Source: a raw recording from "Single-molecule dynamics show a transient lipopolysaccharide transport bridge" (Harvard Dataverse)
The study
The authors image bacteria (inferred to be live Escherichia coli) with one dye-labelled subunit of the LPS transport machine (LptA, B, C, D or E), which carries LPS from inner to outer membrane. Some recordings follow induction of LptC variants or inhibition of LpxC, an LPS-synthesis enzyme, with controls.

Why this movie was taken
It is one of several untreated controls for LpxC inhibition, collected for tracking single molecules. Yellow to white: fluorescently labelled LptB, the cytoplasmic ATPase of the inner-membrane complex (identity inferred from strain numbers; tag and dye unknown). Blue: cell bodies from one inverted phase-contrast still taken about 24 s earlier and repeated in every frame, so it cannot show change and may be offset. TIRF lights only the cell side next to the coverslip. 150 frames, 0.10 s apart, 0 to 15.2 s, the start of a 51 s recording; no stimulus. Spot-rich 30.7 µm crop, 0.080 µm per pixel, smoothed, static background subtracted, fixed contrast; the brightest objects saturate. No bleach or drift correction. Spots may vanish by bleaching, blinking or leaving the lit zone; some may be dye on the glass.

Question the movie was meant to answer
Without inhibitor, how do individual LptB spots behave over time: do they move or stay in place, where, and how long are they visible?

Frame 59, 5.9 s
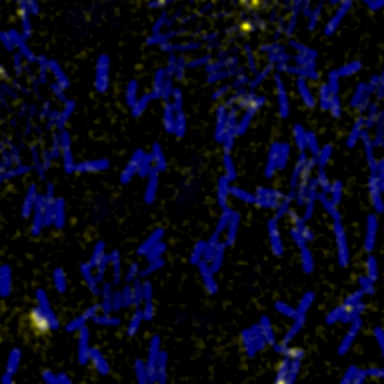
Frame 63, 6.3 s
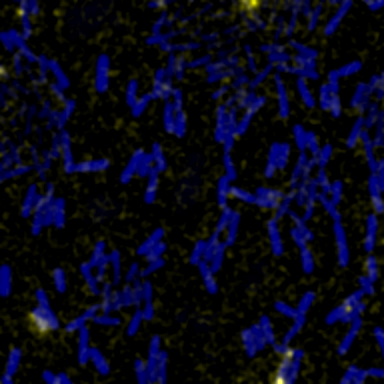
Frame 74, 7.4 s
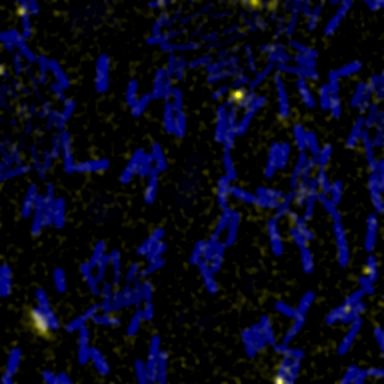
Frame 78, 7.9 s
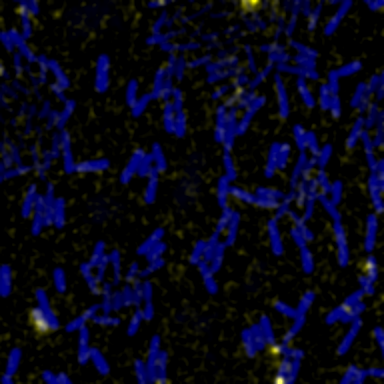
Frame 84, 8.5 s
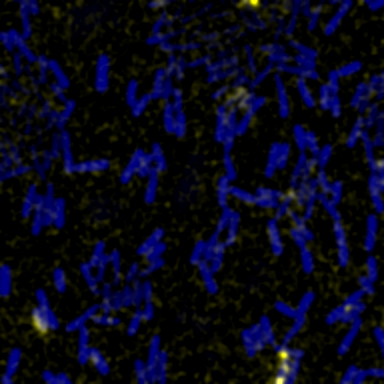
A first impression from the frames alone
A continuous-looking LptB track runs sideways across cell ends for about 2 µm, farther than one rod is wide, then turns back. In the frames, one spot moves almost monotonically from about 5.2 to 7.9 s, roughly perpendicular to the rods, with one dark gap near 7.3 s. It pauses, then returns about 0.8 µm by 8.5 s. The rods are typically under about 1 µm wide (established knowledge) and an inner-membrane protein cannot pass from one cell to its neighbour. One LptB–LptF/G complex diffusing in one membrane, as the notes proposed, is therefore strained. The run is also long and one-sided for D = 0.05 µm²/s, the value assumed in the notes. Inferred alternatives are relay between molecules in adjacent cells, a cell lying crosswise that the phase still misses, motion of a cell pole since that still, or labelled material moving outside the cells.

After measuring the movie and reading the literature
Spot runs lengthwise inside one crosswise cell
A glowing LptB spot does travel about 2 micrometres and turn back, but the cell image, taken 24 seconds earlier, shows a bacterium lying crosswise under its path, so it is most likely protein wandering along one cell rather than passing between cells.

Untestable first: there is no membrane dye and no phase image during the movie, so I cannot prove that the cell stayed put for 24 s or that one molecule made the whole track.

The reader saw a labelled LptB spot move about 2 µm sideways across the ends of side-by-side rods and turn back, and doubted that one molecule in one membrane could do it. The movement is real; the geometry was misread.

The spot is plain from frame 52 to 89. It runs from x 300 to x 275 between 5.2 and 7.9 s and returns to 284 by 8.6 s. Drift, repeated frames and display do not make it: static spots stay within 0.4 px where measurable, and an imposed shift was recovered. Clipping hides only brightness steps. Overlaying one old still on a tight crop did cause the misreading, because the crosswise rod looks like the tops of the vertical ones.

Alone, the still shows that rod. It tilts 16.1° and the track 15.7°; it is about 2.4 µm long and the track covers 2.12 µm. After registration 97-100% of localisations fall on it, with 0.09 µm sideways spread. The phase signal dips where it meets all four neighbours (to 43-64) but stays at 92 or more along it; a true end-to-end junction elsewhere dips to 66. The path crosses 0 visible boundaries. This nearly meets the finding's own refutation test.

Motion spreads along the rod and stays bounded across it. D is about 0.13 µm²/s. Evidence against plain diffusion exists: this is the longest of 302 long tracks, its D is about four times their median, and its 26-frame net run has P about 0.01 among this movie's 15 tracks. Against that, the range has P 0.07 in this movie, the net run 0.58 over all five (a lenient figure, given crowding), and step correlation is no more than exposure blur gives. A directed component stays possible, at about 9%.

The exact event repeats in 0 of 4 other movies. Wide-ranging tracks there mostly run along cells (medians 7-13°), but from only about 19 sites and with several misaligned tracks.

The source paper could not be opened. The nearest opened paper gives TatA-GFP, another E. coli inner-membrane protein, D 0.13 ± 0.03 µm²/s. Only the protein's identity, in one track, is left as new.

Verdict: real spot, real excursion, ordinary explanation most likely. The mechanism is inferred.

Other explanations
1. Directed motion inside that one cell (9%). For: net 2.1 µm in 2.7 s, 18 of 23 consecutive outward steps one way, P about 0.01 within this movie. Against: post hoc choice, step correlation no higher than blurred diffusion gives, reversal. Untested: no second such track.
2. Relay between molecules in adjacent cells (2%). Against: the path lies on one rod with no junction along it, and position continues through the gap.
3. Two molecules in the same crosswise cell, swapped at the 7.3-7.4 s gap (about 15%, inside the best explanation). For: the gap; clipping hides brightness steps. Against: position continues, similar volume. Biology unchanged.
4. Cell or pole moving or rotating since the still (2%). Against: the path fits the still rod over its length, and other spots are static. A 24 s old still cannot exclude it.
5. Material or dye outside cells (2%). Against: narrow confinement to the rod's axis and turning back about 0.3 µm from its end.
6. Drift, repeated frames or display (under 1%): excluded by checks.

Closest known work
PMC4276291 (opened at passages), the nearest: E. coli plasma-membrane proteins by FRAP and TIRF; TatA-GFP D 0.13 ± 0.03 µm²/s, helix1021-GFP about 0.3-0.5, mobile foci in TIRF. Same: inner-membrane protein diffusion at a D like this track's. Differs: other proteins, GFP, mostly FRAP averages. Left as new: only that this is LptB, in one track.
PMC5147803 (opened at passages): single-molecule tracking of TonB and FepA in E. coli; TonB confined within about 0.27 µm radius, with exposure blur simulated. Same: single-molecule tracking in the inner membrane. Differs: confined, not cell-length excursions.
PMC10842706 (source): not available.

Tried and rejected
Boundary crossing: rejected by phase profiles along the path and into four neighbours, with a septum control. Misregistration: four offsets tested, 95-100% of points on the rod; regional offsets vary, but the two lower-right tiles give dy 3, dx -2 to -3. Drift: none, with imposed-shift control. Step persistence: at blur expectation. Long run in other3 as replicate: two spots meet, not used. Automatic tracks in other2 and other5 are too crowded for identity claims. Two further septum-control lines missed cells and are not used.

